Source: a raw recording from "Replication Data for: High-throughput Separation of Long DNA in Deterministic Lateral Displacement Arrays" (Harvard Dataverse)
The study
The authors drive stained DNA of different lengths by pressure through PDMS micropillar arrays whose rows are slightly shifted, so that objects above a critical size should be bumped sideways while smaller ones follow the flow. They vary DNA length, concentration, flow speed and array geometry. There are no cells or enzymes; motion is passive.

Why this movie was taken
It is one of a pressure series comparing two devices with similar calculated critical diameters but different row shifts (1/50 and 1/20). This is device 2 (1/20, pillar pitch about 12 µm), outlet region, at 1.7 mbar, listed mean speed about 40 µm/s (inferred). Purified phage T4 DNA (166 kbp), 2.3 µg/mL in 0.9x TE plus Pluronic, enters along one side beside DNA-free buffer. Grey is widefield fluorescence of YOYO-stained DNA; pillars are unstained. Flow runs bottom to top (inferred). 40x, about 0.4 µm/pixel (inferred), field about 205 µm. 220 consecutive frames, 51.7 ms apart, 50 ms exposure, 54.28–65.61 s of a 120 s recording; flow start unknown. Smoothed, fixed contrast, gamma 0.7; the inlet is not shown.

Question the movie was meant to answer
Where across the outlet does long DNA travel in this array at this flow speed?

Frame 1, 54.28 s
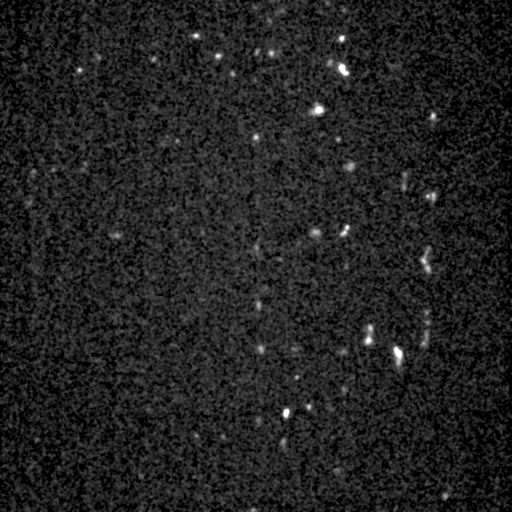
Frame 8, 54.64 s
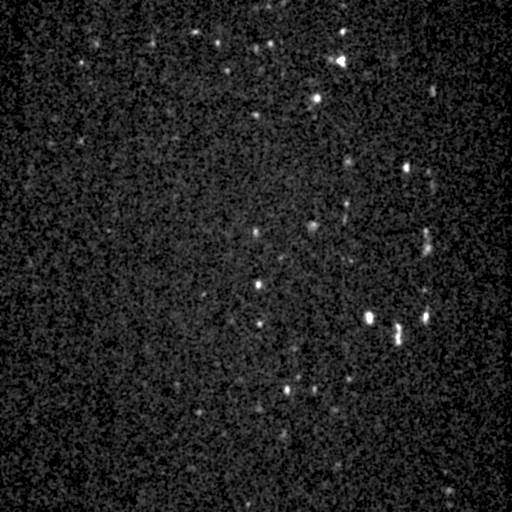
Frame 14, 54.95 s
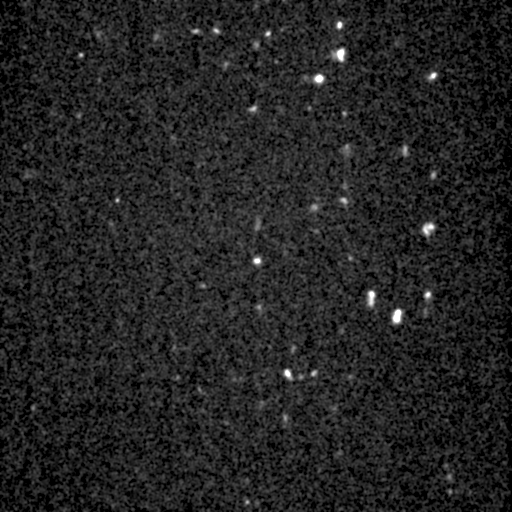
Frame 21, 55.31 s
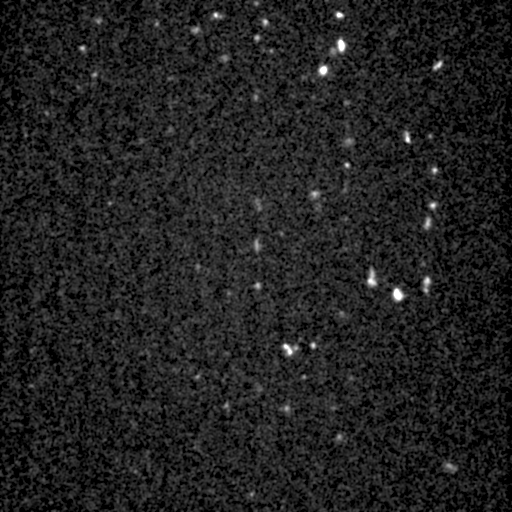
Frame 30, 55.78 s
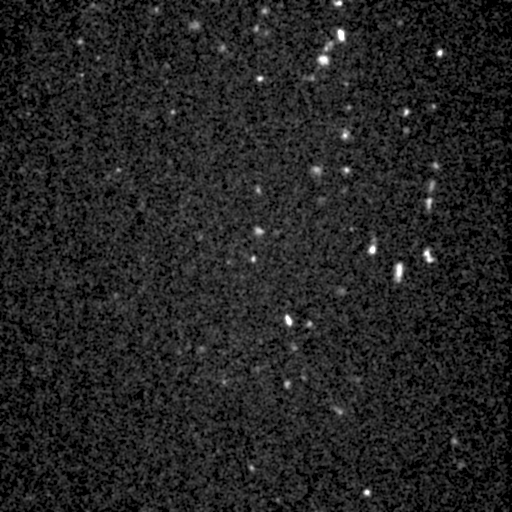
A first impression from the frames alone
T4 coils stretch and gather once per pillar row, so effective size oscillates during transit. Seen: bright neighbours lengthen to about 7-9 µm level with pillars and compact midway between rows. The cycle repeats about every 0.5 s and recurs at levels about one row apart; a central body at 59.04 s does the same. Established: a relaxed chain this long recoils slowly, on a scale that could be comparable to a row transit. Inference: the chain may never reach equilibrium, so the size that matters for bumping would depend on where in the row it meets the dividing streamline and on shape carried over from earlier rows. A single critical diameter does not describe that.

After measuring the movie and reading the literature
Brightest DNA lengthens at each pillar row
In one movie, all 11 of the brightest DNA objects that could be tested were longer when squeezing between pillars than in the slower space between rows, in step with the changing speed of the flow, a behaviour the source paper already describes in words.

The brightest DNA objects in this movie pulse in length once per pillar row. I undid the display gamma, removed the static background, tracked moving objects and measured their spread along the flow, correcting for resolution and motion blur. All 11 testable bright tracks were longer at pillar level than midway, and all 11 remained so after frames with intensity jumps were removed. Mean length is about 7 µm at pillars and 4.1 µm between rows, while width changes the opposite way. The objects named by the reader show it. A row takes about 0.55 s.

The claim does not extend to all T4 coils. In the next brightness tier 10 of 14 tracks lengthened at pillars, only 4 significantly; in the tier below, 3 of 19. The bright objects are about the top fifth by intensity and may include clumps or several molecules.

The cause is only partly settled. Fluid speed changes at least twofold within a row, so any extended line carried by it lengthens and shortens. Pooled length shows no detectable lag behind speed. A passive line reproduces the observed ratio (1.88-1.98) when the objects' own smoothed speed is used, but predicts 2.11 with unsmoothed speed and 2.28-2.47 with the speed of dimmer spots; 10 of 11 tracks swing less than their speed does. I therefore favour advection with some damping. Elasticity, tumbling or resolution could supply the damping, and none was isolated.

Row-to-row memory is weak: successive peak lengths correlate above a permutation null (p 0.001-0.009, four variants), but not at two or three rows. The proposed effect on bumping is untested. The hop detector caught 4 of 4 injected column changes at one brightness, yet no real track changed column, so there was nothing to compare.

Could the imaging have made it? Blur cannot: it is too small, and dim spots at similar speeds do not lengthen. Smoothing and the faint-signal cutoff would more likely shorten a stretched, dim chain. Projection through the depth could hide tilt, and an 11 s excerpt limits the number of molecules. Two faster movies could not test repetition.

The source paper (PMC9611613, opened) already describes blobs between rows joined by stretched segments, expects elongation at all speeds used, and doubts a single critical size. What is added is the phase-resolved measurement, which makes the effect look mostly like ordinary flow kinematics; hence the low interest score.

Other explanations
1. Elastic stretch and recoil as main driver: about 25%. For, swing smaller than passive in 10 of 11 bright tracks and in the middle tier; against, no pooled lag and symmetric entry and exit. Elasticity as a minor contributor is likely.
2. Motion blur: rejected.
3. Independent molecules travelling together, or clumps: not excluded. Bright objects are about the top fifth of tracks by intensity. Only 2 separate-spot pairs were measurable; spacing 9.5-9.8 µm at pillars and 8.0 µm midway, the same sign. By the reader's own refutation rule this goes against an elastic reading, but 2 pairs decide nothing.
4. Segmentation error: gives jumps; the cycle survives their removal in 11 of 11.
5. Shape memory: peak length at successive rows correlates above a permutation null, r 0.09-0.21 against -0.15 to -0.16, p 0.001-0.009 in four variants, 54-98 row pairs from 9-15 tracks; absent at two and three rows (p 0.88, 0.64). Real but weak and one row long; an advected chain or a changing clump could give it too.
6. Effect of shape on bumping: untested. The hop detector flagged 4 of 4 injected column changes (injected spots overlapped by mistake, so this covers one brightness, about 7,800). It found 0 hops in 157 real tracks, including 0 in 21 tracks above 6000 over about 134 rows. With no hop in any class, hop and shape cannot be compared.

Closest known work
Nearest: PMC9611613 (source, opened). Same DNA and kind of array, same blobs between rows and stretched segments, same doubt about one critical size. Left as new: phase-resolved length and width in 11 bright tracks, the pooled lag, the passive-line comparison and weak one-row memory.
PMC10893274 (opened, keyword passages): DNA stretching and orientation switching at pillars in semi-dilute lambda DNA; collective waves, not single chains.
PMC10603618 (opened, keyword passages): viscoelastic DNA waves in pillar arrays; collective.
PMC3639823 (not opened, search listing only): DNA elongated in one heated converging-diverging channel; not a repeated array.
Smith and Chu 1998 and Chen et al. 2015: known only through the source paper, not opened.

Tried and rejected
The first row-pitch fit (31.3 px) and the later automatic fit were rejected; rows were read from the pillar overlay. My first claim that a passive line matches the bright objects was too strong: it depends on which speed profile is used. Separate-spot pairs: 0 under strict criteria, 2 under relaxed ones. The hop detector passed one limited injection test, but no real hop was found. Faster movies could not resolve molecules. Raw lag correlations are biased negative in short tracks, so only permutation comparisons are used. Eight literature searches returned no closer paper than the source.

